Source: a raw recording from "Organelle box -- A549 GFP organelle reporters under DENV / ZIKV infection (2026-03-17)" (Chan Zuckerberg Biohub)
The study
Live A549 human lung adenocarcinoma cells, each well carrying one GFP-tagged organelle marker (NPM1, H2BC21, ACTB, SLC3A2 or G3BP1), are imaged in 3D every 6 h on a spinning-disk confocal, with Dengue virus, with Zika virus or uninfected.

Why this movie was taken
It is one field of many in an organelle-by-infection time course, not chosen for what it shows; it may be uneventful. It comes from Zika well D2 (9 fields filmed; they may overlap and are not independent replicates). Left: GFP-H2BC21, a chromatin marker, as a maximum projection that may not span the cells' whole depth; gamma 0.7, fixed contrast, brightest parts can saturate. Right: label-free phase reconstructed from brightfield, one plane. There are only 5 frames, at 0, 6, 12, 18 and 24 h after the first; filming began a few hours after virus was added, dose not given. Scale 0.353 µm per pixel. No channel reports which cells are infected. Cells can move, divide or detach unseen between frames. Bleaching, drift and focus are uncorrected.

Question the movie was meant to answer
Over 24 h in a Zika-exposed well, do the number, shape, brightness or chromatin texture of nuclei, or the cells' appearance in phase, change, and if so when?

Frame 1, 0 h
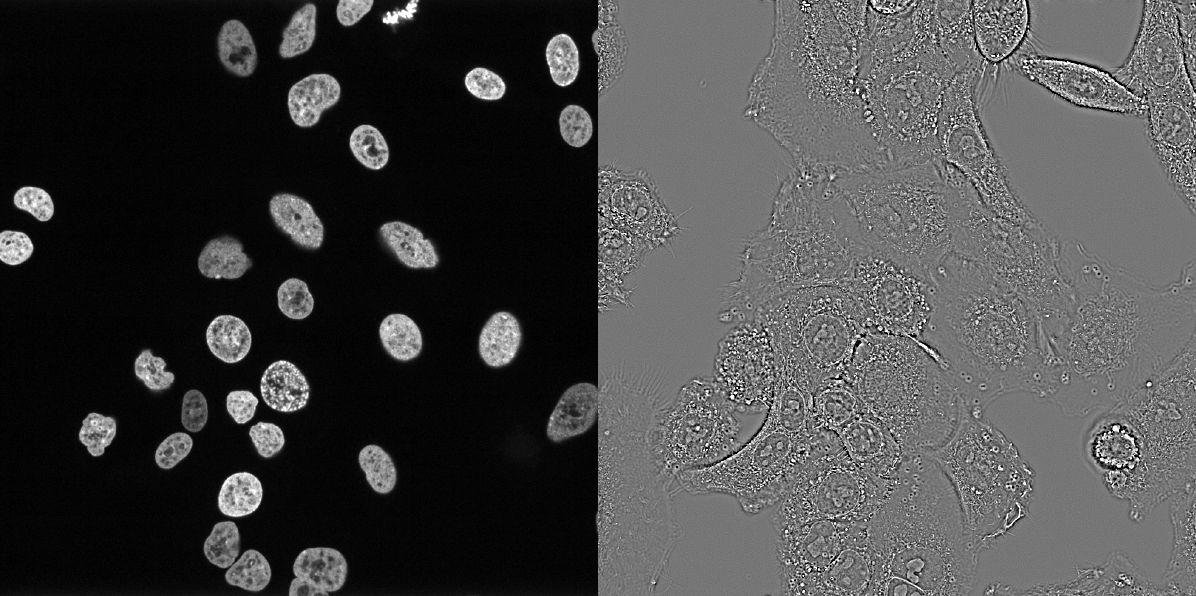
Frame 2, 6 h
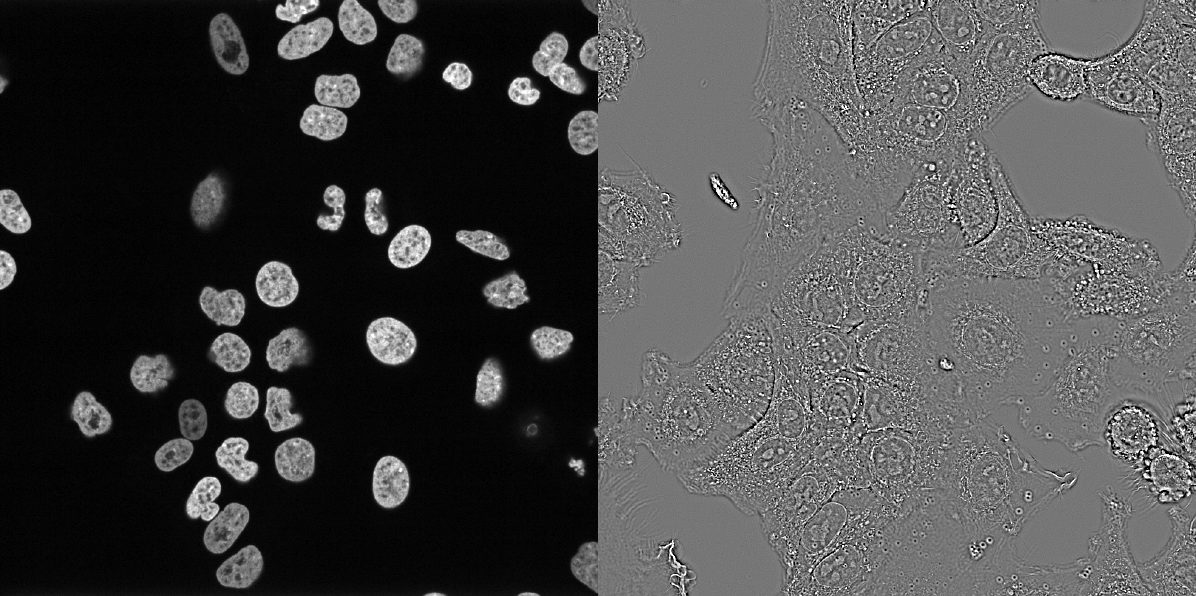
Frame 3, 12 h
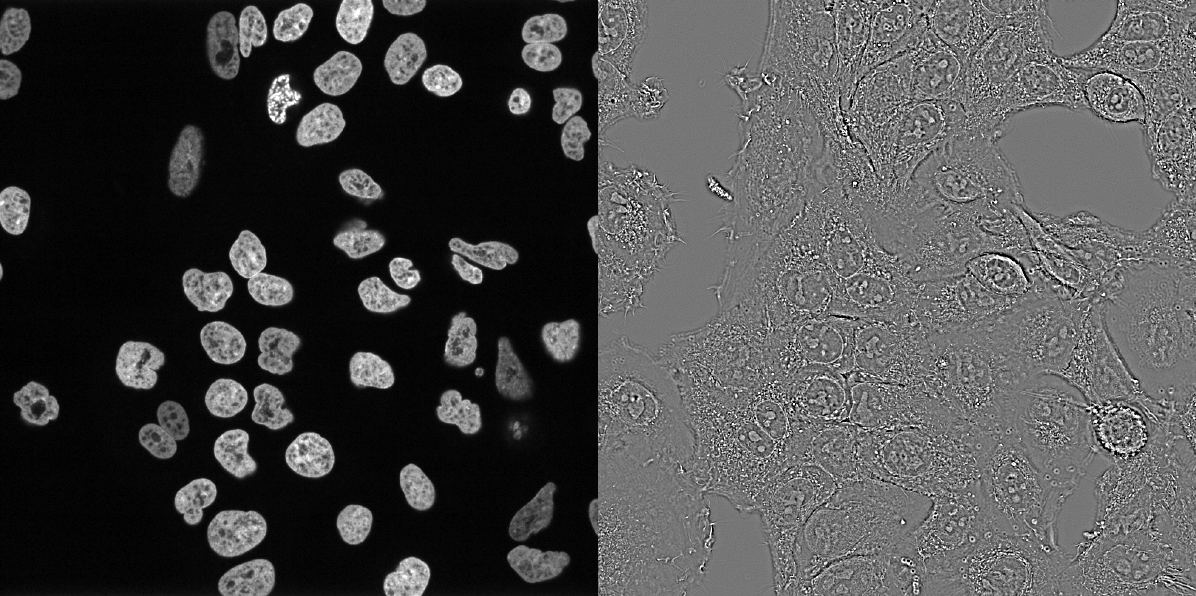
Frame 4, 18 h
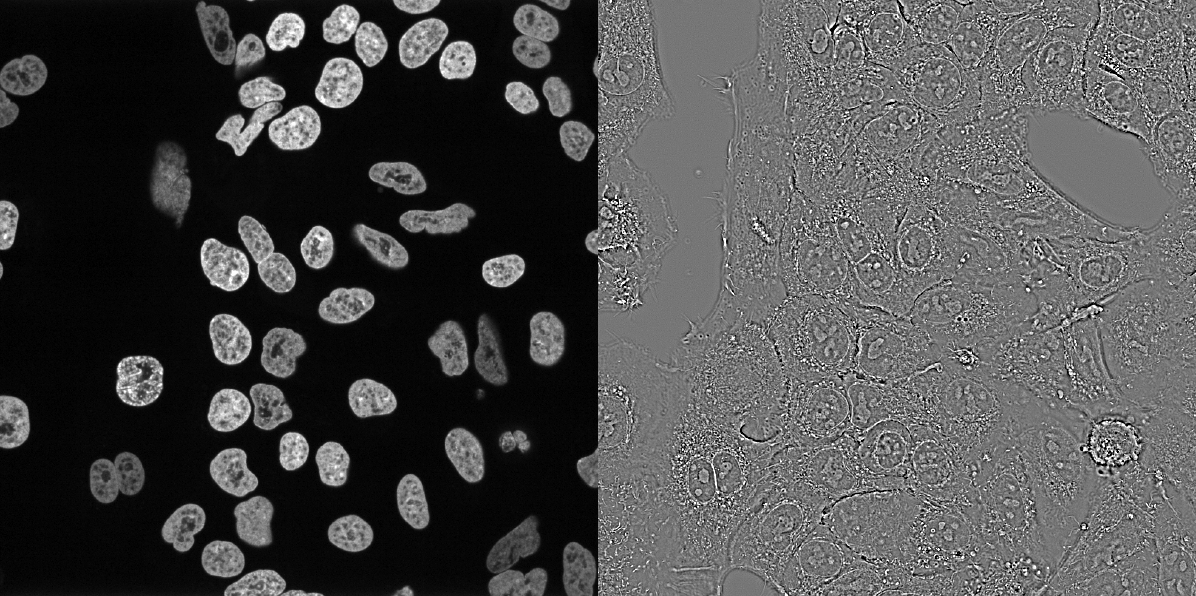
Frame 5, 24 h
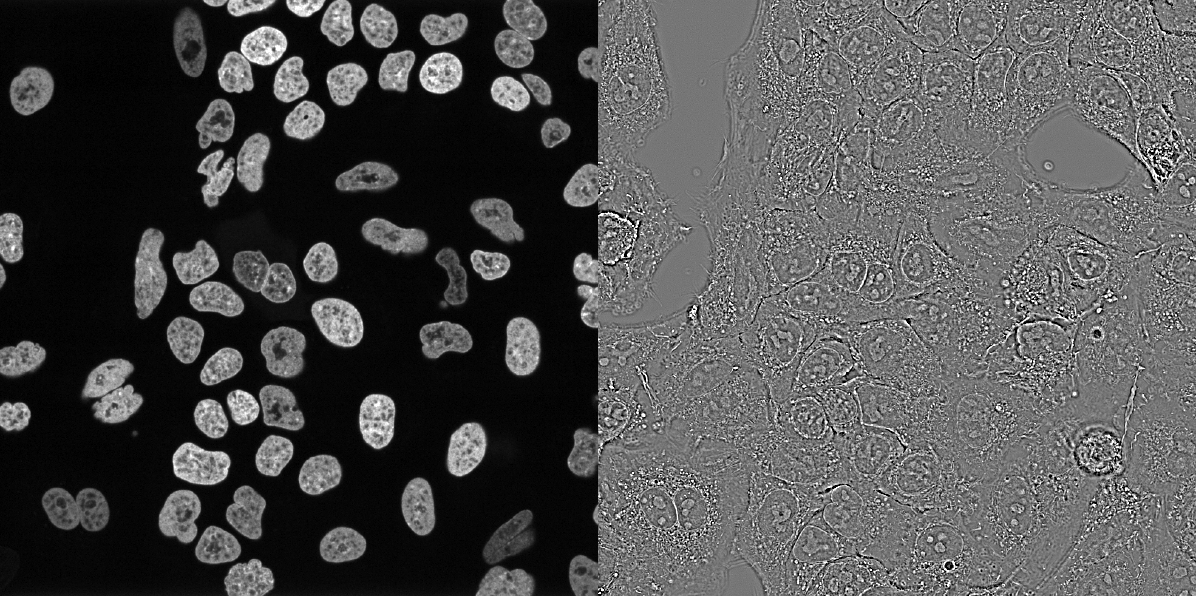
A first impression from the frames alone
Binucleate cell loses nuclear H2B at 24 h while a faint H2B haze fills its cytoplasm. Seen: two touching nuclei replace one by 12 h and stay together. At 24 h both are dim, with a sharp rim and sparse interior chromatin, and a faint signal spreads through flat cytoplasm around both. Neighbours keep their signal and the cell stays attached. Established: H2B is normally held in nucleosomes, so ordinary loss of a soluble nuclear protein would not dim chromatin this much. Inference: histone is being evicted, cleaved or degraded, with or without envelope rupture. Both nuclei change together, which points to a cell-wide trigger rather than a local tear. Infection, failed cytokinesis and early lytic death all remain possible.

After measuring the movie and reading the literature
Two-nucleus cell dims as its cytoplasm glows
In one attached cell of a Zika-exposed well, two touching nuclei together lost about a third to a half of their fluorescent histone signal between 12 and 24 h while a weak but sharply cell-shaped glow filled the surrounding cytoplasm; no other attached, non-dividing cell we could score in six fields matched it, and the cause is untested.

One cell is at issue, and nothing here shows that it was infected. H2B normally stays with DNA through interphase (established knowledge). In this cell, two touching nuclei stand at 12 h where one stood at 6 h; how they arose was not filmed.

At 12 h the surroundings are near background. At 18 h a faint glow of about +4 lies on both sides of the pair and the nuclei have dimmed by 13-19%. At 24 h the glow is about +12 and the nuclei are at 45% and 62% of their 12 h means, with area little changed since 18 h. The glow is flat and ends sharply in a cell-shaped outline, unlike out-of-focus light. Dim regions of chromatin halve while bright foci lose less. In phase, nuclear outlines, nucleoli and texture look ordinary.

Several measurements limit this. The 18 h glow, taken as a number, is matched by about 30 other nucleus-frames, some uninfected; its shape and growth are what support it. The right nucleus's fall is matched elsewhere, and the left is third of 438 links, the two lower being a mislink and a blurred or mislinked nucleus. Rim and texture lie within the range of other cells. Only the combination, and the 24 h glow, are unmatched: 0 other attached, non-dividing cells among 1,148 scored nucleus-frames; 263 more could not be scored. Mitotic cells in Zika and uninfected wells show flat haze at about +5, which proves that the test works and warns that a soluble GFP pool exists.

Could the projection have made it? It could exaggerate the dimming and rim if the nuclei swelled in z or left the sampled depth. It could not readily make a sharp cell-shaped haze. It also forbids a true budget: the visible haze gain is far below the nuclear loss, so simple relocation is not supported.

I commit, at about 0.75, to a real loss of chromatin GFP-H2B signal with some GFP in a cytoplasm shared by both nuclei. Equal change on both sides suggests a cell-wide trigger; this is inference. Early stress or death leads. A viral cause is possible: dengue capsid binds core histones and H2A appears in cytoplasm of infected liver cells, but histone levels there rise; Zika alters pore proteins. The record has no paper, and searches found no live report of this event. Z slices, all fields, viral antigen, an envelope reporter and anti-H2B would decide.

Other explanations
1. Out-of-focus light or overlying cell as the haze: against, sharp border, flat interior, centred on the pair, two frames. About 0.05.
2. Swelling in z, focus or partial projection causing much of the dimming and rim look: not excluded; would not make the haze. Sole cause of dimming about 0.15, contributing about 0.35.
3. Entering or leaving mitosis: mitotic cells show flat haze, about +5, so a free GFP pool exists. Against: interphase nuclei with nucleoli at 18 and 24 h, dimmer not condensed, haze twice as strong. About 0.05.
4. Import block retaining new H2B-GFP: pore proteins are altered by Zika; explains haze, not fast nuclear loss. About 0.15.
5. Envelope rupture: releases the soluble pool; two nuclei equally, and loss of bound histone, need more. About 0.15 as a contributor.
6. Fusion or failed cytokinesis: explains two nuclei, not dimming plus haze; the dim lower-left pair has no haze.
7. Autofluorescence of a sick cell: a rounded, debris-like cell glows at about +8; against, cell looks ordinary in phase and nuclei need a second cause. About 0.1.
These overlap and do not sum to one.

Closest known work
NEAREST, opened at passages: PMC3164731. Dengue capsid binds all four core histones and inhibits nucleosome formation; in infected Huh7 cells H2A is nuclear and cytoplasmic. Same: flavivirus, core histone partly in cytoplasm. Differs: dengue, fixed liver cells, total core histones raised at 24 h (which speaks against simple loss). Left as new: a live, single-cell time course of coupled dimming and haze in both nuclei of one A549 cell, n=1.
PMC7354628 (opened at passages): Zika and dengue protease alters pore proteins in Huh7; no histone result in passages read.
PMC13288479 (opened at passages): Zika in A549 induces aggresomes, delays death; no histone loss in passages read.
PMC11171664, PMC7738882 (abstracts only): PA200-proteasome degrades core histones; no virus or haze.
PMC11980361 (abstract only): picornavirus protease cleaves H2A.
PMC5072618 (abstract only): H2B with IFI16 in herpesvirus response.

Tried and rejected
Haze thresholds without a flatness test hit blurred nuclei, borders and debris. One flagged Dengue cell at 24 h was crowded at a border. A tight linker missed the left nucleus; a looser one found it but also mislinked others. A faint oval at the lower-left border at 24 h is cut off and cannot be judged. Absolute dimness, rim and texture were rejected as specific markers. Bleaching was rejected as sole cause: the median neighbour falls about 7%.

